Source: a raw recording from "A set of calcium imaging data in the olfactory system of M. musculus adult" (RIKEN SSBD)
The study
In vivo two-photon GCaMP imaging of the adult mouse olfactory system, from sensory neurons to mitral/tufted cells, comparing activity during nasal airflow (natural breathing, artificial sniffing or continuous flow) and during odors at several dilutions.

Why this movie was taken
It is one trial of a series that includes odor and increased-airflow trials. The odor is amyl acetate 1:2000 (inferred from a file label), with artificial sniffing at one cycle per 0.6 s (inferred). The site is olfactory bulb glomeruli, with signal from mitral/tufted cell dendrites (inferred); the GCaMP variant is not recorded. Both panels show the same 509 x 24 µm strip, 0.66 µm per pixel. Top: gray fluorescence, lightly smoothed. Bottom: dF/F against the mean of 36-41 s, blurred by 4 µm: black no change, red +30%, yellow +80%, white +150% or more, blue -25%, cyan -50%. Each frame averages 3 scans, 0.106 s apart, from 36.0 to 63.9 s of a 70 s recording. Stimulus times are not recorded; onset near 43 s is inferred from sampled trials of the series, and the end is unknown. No motion or bleaching correction; detector offset not subtracted.

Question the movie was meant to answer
Does fluorescence in this strip change around the odor period, where, in which direction, and with what timing relative to the sniff cycle?

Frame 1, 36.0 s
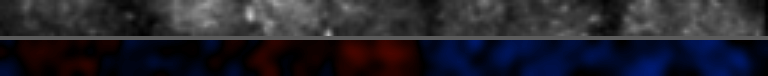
The strip crosses the glomerular layer of the olfactory bulb, where the axons of sensory neurons expressing the same odorant receptor converge on the apical dendrites of mitral and tufted cells. GCaMP here probably reports calcium in those dendritic tufts. They appear as patches of grainy neuropil tens of micrometres across, split by dim gaps that are probably juxtaglomerular cell bodies or unlabelled tissue. In other work, sensory axons excite the tufts with glutamate, while periglomerular and short-axon cells inhibit them within and between glomeruli. Airflow alone also drives sensory neurons and helps set the resting activity of each glomerulus [PMC13116878], so each inhalation can drive some glomeruli without added odor. The trial asks how amyl acetate changes that sniff-paced activity, by raising or suppressing calcium glomerulus by glomerulus.

The bulb is now in its pre-odor state, about 7 s before the inferred onset. Calcium is not uniform: a patch of neuropil just inside one dim gap sits about 4% above its own baseline mean, with weaker rises farther inward, while the glomeruli across the gap sit about 5% below. These regions may be at different phases of the sniff rhythm, since one frame covers only about a sixth of a cycle. Slow spontaneous fluctuation or slight motion could also explain it, and one frame cannot decide.

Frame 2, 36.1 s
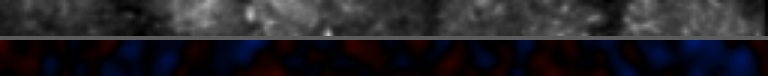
The pre-odor pattern does not hold: within 0.1 s the raised neuropil just inside the gap falls from about 4% above its mean to near it. The broad low across the gap recovers from about 5% below, leaving only the neuropil at that end slightly under its baseline. What remains is a fine mix of small rises and dips that does not follow glomerular borders, so no glomerulus is clearly active or suppressed.

The two changes are opposite in sign and each is shared across tens of micrometres of neuropil. That is hard to get from photon noise, and the speed argues against slow spontaneous drift. A sniff-paced rise on one side as the other decays is therefore plausible. Slight tissue movement from breathing or pulse could still contribute, and only repetition every 0.6 s would favour the sniff.

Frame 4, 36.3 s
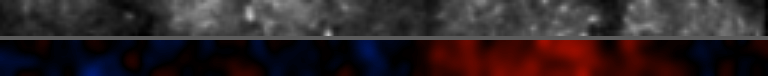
One large glomerulus, or a pair of close neighbours, is now activated together before any odor is expected. Calcium in its dendritic tufts has climbed over about 0.3 s from roughly 5% below its mean, through 9% above it at 36.2 s, to about 11% above it now, and slightly higher near the outer gap. The rise fills about 110 µm of neuropil and stops at the dim gap on the inner side. It reappears more weakly, at about 5%, across the other gap, in the near part of the next glomerulus, while the rest of the strip stays near baseline.

A rise that respects a glomerular border and builds over several frames is hard to explain by photon noise, and its evenness argues against tissue shift. A climb lasting about half a sniff fits a volley from sensory axons, probably driven by inhaled air through pressure or background odor. A spontaneous burst coordinated by external tufted cells is also possible. The low and recovery noted earlier on this side could then be the trough of a sniff cycle, but only a repeat about 0.6 s later would support that.

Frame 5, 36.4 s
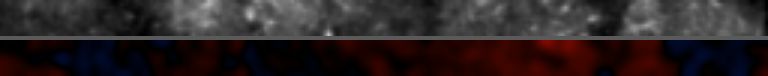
The activated glomerulus is now past its peak. Calcium in its tufts falls from roughly 11% above baseline to about 7% within 0.1 s, and the loss is shared across the whole neuropil, with the outer part dropping from about 14% to 7% and the inner part from 10% to 5%. A partial fall over about 0.1 s is plausible for GCaMP as calcium is cleared from the dendrites. It suggests a brief volley of excitation that has ended, rather than sustained drive. Feedback inhibition from periglomerular cells could shorten it, but calcium imaging here cannot show that.

As it decays, the neuropil across its inner gap begins a slight rise, to about 3%, which could be a later phase of the same sniff. Across the outer gap, the near part of the next glomerulus keeps its weaker rise while its far part is not distinguishable from baseline, so neither lateral inhibition nor a second glomerulus needs to be invoked. A climb and early decay within about 0.4 s would fit inside one sniff cycle, though the rhythm still has to repeat.

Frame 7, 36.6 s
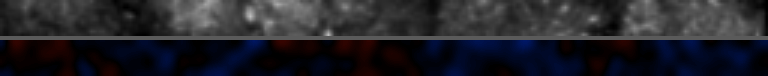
The activated glomerulus has finished its calcium transient and now sits slightly below its own mean. The inner tufts cross below baseline first while the outer part keeps a trace of the rise; about 0.1 s later nearly the whole neuropil is low, by only about 3%. From the low at 36.0 s to this one the rise and fall took about 0.6 s, the length of one sniff, which favours a brief volley over sustained drive. The near part of the neighbouring glomerulus across the outer gap loses its weaker rise too, so both probably shared the same input timing.

The undershoot need not mean inhibition. The baseline averages 5 s of activity, so if each sniff evokes a transient, the troughs must fall below that mean. Periglomerular inhibition could deepen it, but this signal cannot separate the two. On the inner side of the gap, a weak rise of about 3% lingers as this glomerulus falls, then fades. If sniffing paces this glomerulus, calcium should climb again at about 36.8-36.9 s.

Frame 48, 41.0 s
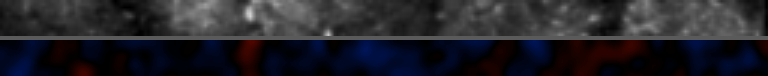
Before odor, the glomerulus that was active earlier is paced by the sniff. From 36 to 41 s its tuft calcium rises and falls every 0.6 s, by about 7% either side of its running mean. Shortly before this frame it fell over about 0.3 s to roughly 12% below baseline at 40.8 s, then returned to baseline by 41.0 s. The low before it, about 10% below, came 0.5-0.6 s earlier. The fall filled the same neuropil between the same two dim gaps, which favours calcium in one glomerular unit over noise or tissue shift.

The outer neighbour follows in step with swings about half as large, so the same inhaled air probably drives both. The neuropil across the inner gap cycles at the same period but about half a cycle out of phase, by roughly 3%. Later sensory input there, or inhibition between the two, could produce that offset. The crests have also drifted lower over these 5 s, so inhalation-driven excitation probably varies slowly as well as from sniff to sniff. No other glomerulus shows a lasting change.

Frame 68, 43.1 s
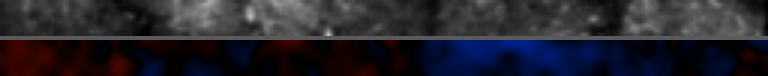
The sniff-paced glomerulus is still cycling every 0.6 s, from a lower level. Calcium in its tufts bottoms out at about 13% below baseline at 42.6 s, returns to baseline by 42.8-42.9 s, then is falling again, to roughly 7% below, by 43.1 s. The 42.6 s trough falls three cycles after the one at 40.8 s.

Inhaled air probably drives a volley of sensory input each cycle, and calcium clears between volleys. Here the peaks barely reach the pre-odor mean, and the cycle average has slipped to about 5% below it, so drive may be weaker than average, or inhibition stronger. Recovery within 0.2 s shows that bleaching does not make these troughs.

The outer neighbour dips weakly in step. At the strip's opposite end, calcium edges up by about 4% in this last frame, only just beyond its usual flicker. No glomerulus yet shows a distinct odor response, though onset is only inferred.

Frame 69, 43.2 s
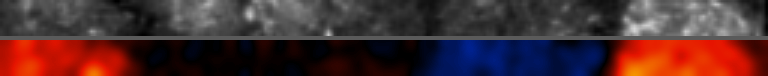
Two glomeruli at opposite ends of the strip have switched on together, the first response large enough to attribute to amyl acetate. In the outer neighbour, tuft calcium jumps from near baseline to an average of about 37% above it within one frame. The opposite-end glomerulus climbs from about 4% to 27%, so its slight rise one frame earlier may have been the leading edge. Both rises stop at glomerular borders while the middle neuropil stays near baseline, which argues against tissue shift. Probably odor-laden air has reached sensory neurons whose receptors bind amyl acetate, and their axons are releasing glutamate onto these tufts. The outer neighbour rises almost evenly across its width, as expected of one glomerulus with one input.

The fluctuating glomerulus is about 9% low, no deeper than its pre-odor troughs. Lateral inhibition is possible, but a sniff trough explains it equally well; failure to recover by about 43.4 s would favour suppression.

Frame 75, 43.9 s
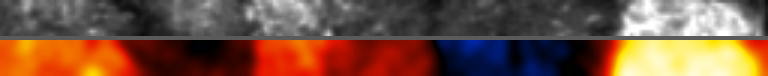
Amyl acetate now drives at least three glomerular regions, each with its own timing. The outer neighbour climbs to roughly 120% above baseline by 43.5 s, dips to about 105% at 43.7 s and is rising again by 43.9 s. A sniff-sized dip is therefore already present, riding on a high level that probably reflects calcium not cleared between inhalations. The opposite-end glomerulus peaks near 45% at 43.3 s, relaxes to about 25%, then rises to 50% at 43.9 s. Its two steep climbs begin about 0.6 s apart, which fits renewed sensory drive from the next sniff.

A middle glomerulus joins late, starting around 43.4-43.5 s and reaching roughly 40% by 43.7 s, while adjoining neuropil reaches only about 20-25%. The sharp step between them suggests separate glomeruli. Less sensitive receptors or slower recruitment within the bulb could explain the lag.

The fluctuating glomerulus returned to about 4% above baseline at 43.4-43.5 s before slipping to about 4% below. That argues against immediate suppression and favours its ongoing sniff rhythm.

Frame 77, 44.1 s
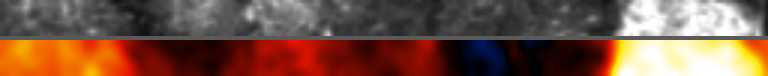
The second odor-laden inhalation renews the lasting responses while the middle glomerulus is already shedding calcium. The middle tufts fall from about 36% to 22% above baseline in 0.2 s, narrowing but not erasing the step with the adjoining neuropil, which falls to about 13%. Their late volley has probably ended, and GCaMP is reporting clearance, perhaps aided by periglomerular inhibition.

The opposite-end glomerulus crests near 58% at 44.0 s, about 0.6-0.7 s after its first peak, which supports a fresh volley from the next inhalation, and is just starting to fall. The outer neighbour climbs further, to roughly 135-140%, about 0.1 s behind it. That second crest exceeds the first, so the indicator was not saturated by the earlier response.

The fluctuating glomerulus returns to baseline, about 0.6 s after its last recovery, leaving only an inner patch low. This again favours sniff pacing over lasting suppression. If the middle glomerulus is paced too, it should rise again by about 44.3 s.

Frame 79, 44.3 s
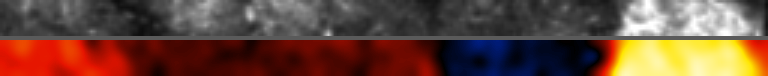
All the responding glomeruli are now losing calcium together, as expected in the gap between inhalations. The opposite-end glomerulus falls from about 50% to 30% above baseline in 0.2 s, a little above the level it reached after its first peak. The outer neighbour drops from roughly 140% to 110%. Its second and larger dip on the sniff timescale argues further against saturation and suggests that slow clearance and repeated volleys sustain its high level. The fluctuating glomerulus slips from about baseline to 4% below, mostly in its inner part. That is shallower than its pre-odor troughs, so lateral inhibition by the odor is not needed to explain it.

The middle glomerulus does not rise as I predicted: it sinks to about 10% above baseline and becomes hard to distinguish from the adjoining neuropil. Its earlier rise may have been a transient at odor arrival, later curtailed by periglomerular inhibition or weaker sensory drive, rather than a sniff-paced response. The bright neuropil between it and the opposite-end glomerulus has meanwhile crept up to about 8-9%, a slow rise that could be weak recruitment or out-of-focus signal. The next inhalation should lift the opposite-end glomerulus by about 44.6 s.

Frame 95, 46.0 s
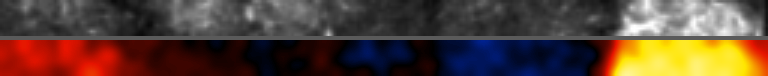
The response to amyl acetate has narrowed to two glomeruli, which now follow the sniff from a lower level. The opposite-end glomerulus falls to about 20% above baseline at 45.5 s, rebounds to about 40% at 45.8 s and is falling again by 46.0 s. That crest comes three 0.6 s cycles after the one at 44.0 s. The outer neighbour swings between about 75% and 107%, peaking roughly 0.1 s later. Each inhalation probably still delivers a volley, but smaller peaks suggest receptor adaptation or presynaptic inhibition of the sensory axons.

The middle glomerulus is back near baseline throughout the cycle, supporting a transient response to odor arrival. The neuropil on its outer side is marginally low, within its usual flicker.

The fluctuating glomerulus still crested at or just above baseline at 44.7 and 45.3 s, then fell to about 10% below and recovered only to about 4% below at 45.9 s. Its rhythm persists, but its average is slipping about 2 s into the response. Mild, delayed suppression is possible, although its crests had already been low before the odor.

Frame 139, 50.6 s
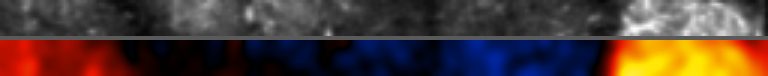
Both responding glomeruli have adapted further but still follow the sniff. Over one cycle, the opposite-end glomerulus falls to about 6% above baseline at 50.3 s and recovers to about 24% at 50.5 s. The outer neighbour falls to about 40% and climbs back to about 70% by 50.6 s, again slightly later. Their swings are about as large as at 46 s, so what has shrunk is mainly the sustained calcium beneath each volley. Receptor adaptation, presynaptic inhibition of the sensory axons or fading odor could each lower it, but the continuing rhythm shows that each inhalation still excites these tufts.

The fluctuating glomerulus is lowest at 50.3 s, about 14% below baseline, and recovers only to about 8% below. Since about 46 s its average has stayed 8-10% below baseline and its swings have been roughly half their pre-odor size. That strengthens the case for mild suppression, perhaps by lateral inhibition, though weaker airflow drive remains possible. Uncorrected bleaching could add a little, but it would not halve the rhythm, and the otherwise unresponsive middle neuropil is only marginally low.

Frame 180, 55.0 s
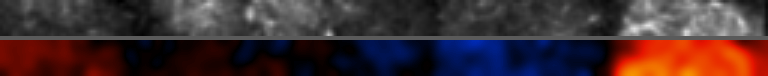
The two responding glomeruli are now adapting differently. The outer neighbour keeps losing sustained calcium: its sniff trough falls to about 23% above baseline at 54.6 s and its crest reaches only about 50%, against roughly 40% and 70-75% at 50 s. The opposite-end glomerulus has nearly levelled off, still cycling between about 8% and 24%. Each inhalation therefore still excites both sets of tufts, through a step up within 0.1 s at 54.7 s at the opposite end and a slower climb in the outer neighbour about 0.1 s later. Fading odor would probably lower both, so the difference points to adaptation or presynaptic inhibition specific to each glomerulus. However, the larger response may simply have further to fall.

The fluctuating glomerulus still cycles between about 14% and 5% below baseline, without full recovery. The middle neuropil remains near baseline, which makes bleaching an unlikely main cause and keeps mild suppression or weaker airflow drive open.

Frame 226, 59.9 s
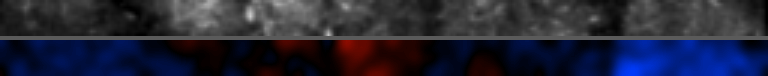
The odor response has ended, and both responding glomeruli have fallen below their pre-odor means. Their last sniff-evoked crests came at 54.8-54.9 s; the next volley failed to appear, and calcium ran down to baseline by about 55.4-55.6 s. The outer neighbour continued to about 12-13% below baseline by 56.4 s and has stayed near 14-15% below since. The opposite-end glomerulus lies only about 5% below. Neither is clearly paced, so amyl acetate has probably been withdrawn, and the outer neighbour has also lost the airflow rhythm it showed before odor. Adapted sensory neurons, lingering presynaptic inhibition or hyperpolarized tufts could each explain that; calcium imaging cannot separate them. One thin process inside it stayed raised until about 56.1 s, so calcium cleared more slowly there.

The fluctuating glomerulus has done the opposite. Within one sniff of the last odor volley it rose to about 7% above baseline at 55.5 s, and crests reached 12-14% at 56.0-58.5 s, with swings back to pre-odor size; the latest, at 59.6 s, is about 9%. This rebound at odor offset strengthens the case that odor had mildly suppressed it, though altered airflow remains possible. Across its inner gap, neuropil rises by about 5% at 59.3 and 59.9 s, when this glomerulus is low.

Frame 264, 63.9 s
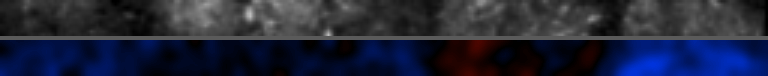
Sniff-paced activity continues without the odor response. Calcium in the fluctuating glomerulus falls from about 8% above baseline at 63.2 s to 10% below at 63.6 s, then climbs to a weaker crest by 63.8 s, mainly in its inner part. Crests about 0.5 s apart fit the 0.6 s sniff within frame spacing. The swings match the pre-odor ones in size and straddle baseline again, strengthening the case that odor mildly suppressed it, though variable airflow drive could do the same.

The neuropil across its inner gap is highest, at about 4%, at 63.6 s, when this glomerulus is lowest. The two have been half a cycle apart before and after odor, which supports a different sniff phase, perhaps from later sensory input or release from inhibition, although the rise is small.

The outer neighbour remains about 15% low without clear pacing, so its undershoot has lasted at least 8 s. The opposite-end glomerulus is only about 2-7% low. The deeper deficit follows the stronger response and comes with a lost rhythm, which fits adaptation or lasting inhibition better than uniform bleaching.

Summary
Sensory axons excite mitral/tufted dendrites in glomeruli, and GCaMP here probably reports calcium in those tufts. Before odor, one glomerulus already cycled every 0.6 s by about 7% around its mean, probably driven by inhaled air; the outer neighbour followed in step, and neuropil across the inner gap ran half a cycle out of phase. At 43.2 s the outer neighbour and the opposite-end glomerulus switched on together, as expected if amyl acetate had reached their sensory neurons. The outer neighbour reached about 140% above baseline at 44.1 s and the opposite-end one about 58%. A middle glomerulus joined at 43.4-43.5 s, peaked near 40%, and was back near baseline by 46.0 s.

The two lasting responses declined while still following the sniff, so sustained calcium adapted more than the volleys. Their last crests came at 54.8-54.9 s and calcium reached baseline by about 55.4-55.6 s, giving a response of roughly 12 s. Both responders then sat below baseline, the outer one by about 14% and without its rhythm, whereas the fluctuating glomerulus rebounded at once and kept cycling to 63.9 s.

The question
The movie largely answers it. Fluorescence rises in two glomeruli from 43.2 s to about 55.5 s, and transiently in a third (43.4 s to about 45 s). The rises stop at glomerular borders. The two lasting responders are paced by the sniff: opposite-end crests at 44.0 and 45.8 s are three 0.6 s cycles apart, and the outer neighbour peaks about 0.1 s later.

The fluctuating glomerulus decreases. Its average sits 8-10% below baseline from about 46 to 55 s with its swings halved, and by 55.5 s it is above baseline. It was already drifting low before odor, but the shrunken rhythm and the prompt rebound favour real suppression. In the companion increased-airflow trial of this strip the same glomerulus rises by more than 50%, so it is an airflow-driven glomerulus that amyl acetate did not excite. Lateral inhibition or reduced sensory drive could lower it; in other work suppressed mitral/tufted calcium was nearly always matched by reduced glutamate input [PMC8059884]. Without recorded stimulus or sniff times, neither latency from odor onset nor absolute inhalation phase can be measured, and one odor trial cannot show reproducibility.

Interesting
1. The middle glomerulus responds late and briefly while its neighbours continue. In the airflow trial it shows a similar brief rise at the same time, about 10%, so part of the response may mark a change at stimulus onset rather than the odor itself. Inhibition recruited within the bulb may cut it short, or its sensory input may adapt quickly. I am confident of the time course, not the cause. Blank trials, and imaging sensory axons and tufts together with GABA receptors blocked, would help separate these.

2. The outer neighbour falls about 14% below baseline within a second of the response ending and stays there, with its airflow rhythm gone. In the airflow trial both glomeruli that responded also fell about 10% below baseline afterwards, so the deficit follows strong activation rather than uniform bleaching or a focus drift peculiar to one spot. Adapted sensory neurons are a likely cause, as reported after a 30 s odor [PMC4585128], but lasting inhibition is not excluded. Confidence is moderate. The opposite-end deficit of about 5% is less telling, since a similar drop follows airflow that barely excited it. Longer recording and a calcium-insensitive reference would test it.

3. The neuropil across the fluctuating glomerulus's inner gap peaks when that glomerulus is lowest, clearly before and after odor and in the airflow trial too. Adjacent glomeruli may be driven at different sniff phases, or one may inhibit the other. I am confident of the opposite timing, not the cause, as the swing is only about 3% and small breathing movements could contribute. Averaging many recorded sniffs, then silencing short-axon or periglomerular cells, would test it.

